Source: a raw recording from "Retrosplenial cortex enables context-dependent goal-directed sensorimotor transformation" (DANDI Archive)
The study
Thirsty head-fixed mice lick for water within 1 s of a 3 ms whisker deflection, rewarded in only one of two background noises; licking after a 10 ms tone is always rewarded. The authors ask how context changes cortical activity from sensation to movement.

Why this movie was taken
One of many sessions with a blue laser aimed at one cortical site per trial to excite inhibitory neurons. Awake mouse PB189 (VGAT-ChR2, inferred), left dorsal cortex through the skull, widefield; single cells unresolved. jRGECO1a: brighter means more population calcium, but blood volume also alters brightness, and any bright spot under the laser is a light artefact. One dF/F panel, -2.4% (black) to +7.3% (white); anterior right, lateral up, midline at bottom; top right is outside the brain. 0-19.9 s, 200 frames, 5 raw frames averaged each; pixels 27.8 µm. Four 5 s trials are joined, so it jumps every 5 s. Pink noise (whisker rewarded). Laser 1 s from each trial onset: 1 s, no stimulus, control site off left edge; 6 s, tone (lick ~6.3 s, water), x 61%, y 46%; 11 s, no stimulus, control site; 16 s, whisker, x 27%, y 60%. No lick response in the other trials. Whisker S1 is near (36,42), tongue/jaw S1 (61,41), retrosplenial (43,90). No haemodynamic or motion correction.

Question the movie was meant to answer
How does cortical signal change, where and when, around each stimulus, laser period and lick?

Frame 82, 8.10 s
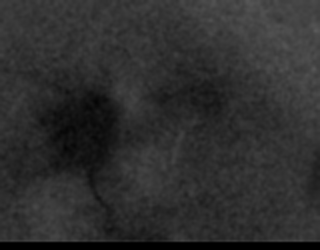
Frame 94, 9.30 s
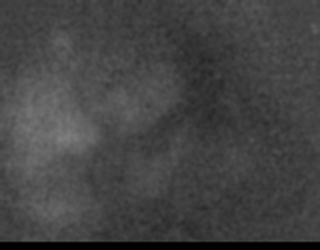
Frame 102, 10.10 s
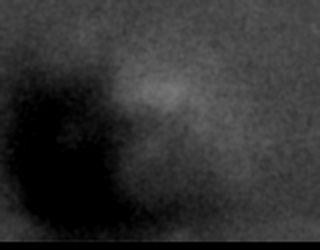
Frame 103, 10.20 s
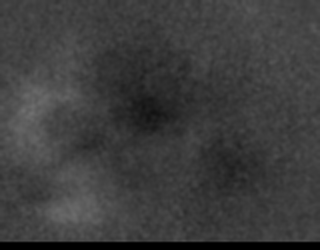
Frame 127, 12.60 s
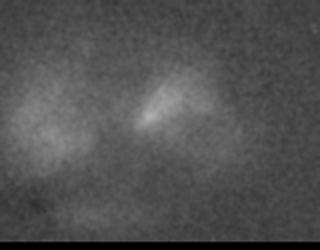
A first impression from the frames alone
Posterior off-states come in bursts about 0.2-0.4 s apart, suggesting a 3-5 Hz waking rhythm. Frames and notes: without light, posterior signal hits or nears the floor at 8.2, 8.4 and 8.7-8.8 s, dips at 10.1, 10.4 and 10.6 s, again at 18.1 and 18.4 s, and at 19.6 and 19.9 s, recovering in between. The floor at 10.1 s is gone one frame later. Known: slow 3-5 Hz membrane oscillations occur in visual cortex of awake mice. Inference: these bursts may be a population form of that rhythm, linked to low engagement. At 10 Hz the averaged movie barely samples it, so the notes' separate 'off-states' could be cycles of one oscillation.

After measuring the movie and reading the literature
Fast cortical dips are real; rhythm is unsupported
When the back of an awake mouse's cortex goes dim, its calcium signal flickers by brief dips a few tenths of a second apart, but their timing is no more regular than the same values in shuffled order, so a 3-5 Hz rhythm is not supported.

The reader's rhythm was tested first and came out against: only 1 of 17 low-signal stretches is more periodic than its own shuffled samples, the chance rate. The link to low engagement cannot be tested here: there is no pupil or face data, and the only rewarded miss was a laser trial.

The dips themselves are real. Posterior signal falls at each listed time, by up to 2.5% within one 0.1 s frame and back in the next, as at 10.1 s, as local patches that change shape. Recovery between dips is often slight, as at 8.2-8.7 and 18.1-18.4 s, and every low stretch of this movie touches the display floor.

What repeats is state dependence. In 16 of 17 dim stretches, from four 10 Hz calcium movies and three mice, 3-5 Hz power exceeds that of bright stretches of the same movie, about 14-fold (p=0.0005). It survives removing laser frames (9 of 10) and the following second (8 of 9), and holds in 6 of 7 unclipped stretches. The one calcium-insensitive mouse shows it in 0 of 3. Blood or motion is therefore unlikely, on one control animal. Single-movie tests with a broader measure were mostly not significant. Nor is it purely posterior: whisker cortex shows it in 15 of 15, tongue cortex only 7 of 14, and in this movie retrosplenial cortex 1 of 3.

The 0.2-0.4 s spacing can be produced by the averaging. Any series sampled at 10 Hz has minima three to four frames apart, and shuffled samples give nearly the observed intervals. Five-frame averaging also passes half the amplitude at 6 Hz, which folds into the band. A bump near 4 Hz beats autoregressive noise but not shuffling (p=0.10). The test had some power: a steady injected 4 Hz rhythm holding 70% of variance was found in 5-9 of 17 stretches, but one holding 30% in 0-3. A dominant steady rhythm is disfavoured; a weak or drifting one is open. The raw 50 Hz frames would decide.

Source passages read do not mention this activity. The nearest opened paper, PMC7758730, already reports widefield calcium 3-6 Hz power that varies with state across cortex; PMC12894671 shows 5-Hz bouts in visual and retrosplenial cortex by voltage imaging. Left as new is only the dependence on local dimness.

Seen: dips and their state dependence in these movies. Inferred: synchronised population activity. Untested: mechanism, visual-area identity, arousal. Verdict: observation confirmed, rhythm not supported (about 25%).

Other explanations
1. Irregular local down-states; the 0.2-0.4 s spacing comes from sampling. White noise has minima every 2.99 frames, a random walk every 3.97, and 1 of 17 runs is rhythmic. Against: weak 4 Hz bump. About 55%; preferred.
2. True 3-6 Hz rhythm. For: bump, band, published precedents. Against: 1 of 17 runs; shuffled data look alike. About 25%.
3. Faster (>5 Hz) fluctuation folded down. Averaging 5 raw frames still passes 52% of amplitude at 6 Hz and 24% at 8 Hz (calculated), so aliasing is possible. Not testable here. About 12%.
4. Blood, motion or lamp. Against: 0 of 3 tdTomato runs, one-frame recovery, local shape. One control animal only, no blood channel. About 5%.
5. Laser or its after-effect. Against: 8 of 9 runs remain after removing laser plus 1 s. About 3%.
6. Display clipping. Cannot create the state difference in the 6 of 7 unclipped runs, but affects every main-movie low run and may distort dip shape.

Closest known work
Nearest: PMC7758730 (Cortical State Fluctuations during Sensory Decision Making, 2020; passages opened): widefield calcium in task mice; 3-6 Hz power higher before Miss than Choice trials, across cortex, largest in somatomotor areas; signal reads out local spiking to ~8 Hz. Same: method, band, state dependence, several areas. Differs: tied to engagement, not local signal level. Left as new: only the dependence on local dimness, in three mice.
PMC12894671 (5-Hz oscillations in visual and retrosplenial cortex, 2026; passages opened): voltage imaging of spontaneous and evoked 5-Hz bouts in V1 and RSC, median spontaneous duration 480 ms. Same: regions, band, awake widefield. Differs: voltage and a proper bout detector.
PMC8018737 (visual-familiarity 5-Hz oscillations in V1, 2021; abstract only): patch-clamp, visually evoked.
PMC5444194 and PMC8815448 (visually evoked 3-5 Hz membrane oscillations; waking-state alpha oscillations): attempted, not openly available; known only through citation in the papers above.

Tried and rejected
Whole-trial spectra: no 3-5 Hz bin above the AR(1) 95% line in any movie. Single-movie SD-by-state tests mostly non-significant (posterior p 0.17, 0.30, 0.05, 0.01; tdTomato 0.44; 6.7 Hz movie 0.14). First low-state surrogate lacked the selection step; replaced. Per-run rhythm test: 1 of 17, with injected positive control. Other areas, low runs above median high run: lateral posterior 14/15, medial posterior 13/13, whisker S1 15/15, retrosplenial 12/14, tongue S1 7/14 (p 0.10). In the main movie itself retrosplenial is 1/3 and tongue S1 0/3, so the effect there does not include retrosplenial. In medial posterior the 3-5 Hz share did not beat AR(1) noise (p 0.12). In tdTomato, lateral posterior and S1 were each 2/2, with very small absolute power (at most 0.011). ROIs, thresholds and exclusions are uncorrected for multiplicity, and runs within a trial are not independent. Engagement: not testable; the one rewarded miss in the main movie is a laser trial, with no pupil or face data.

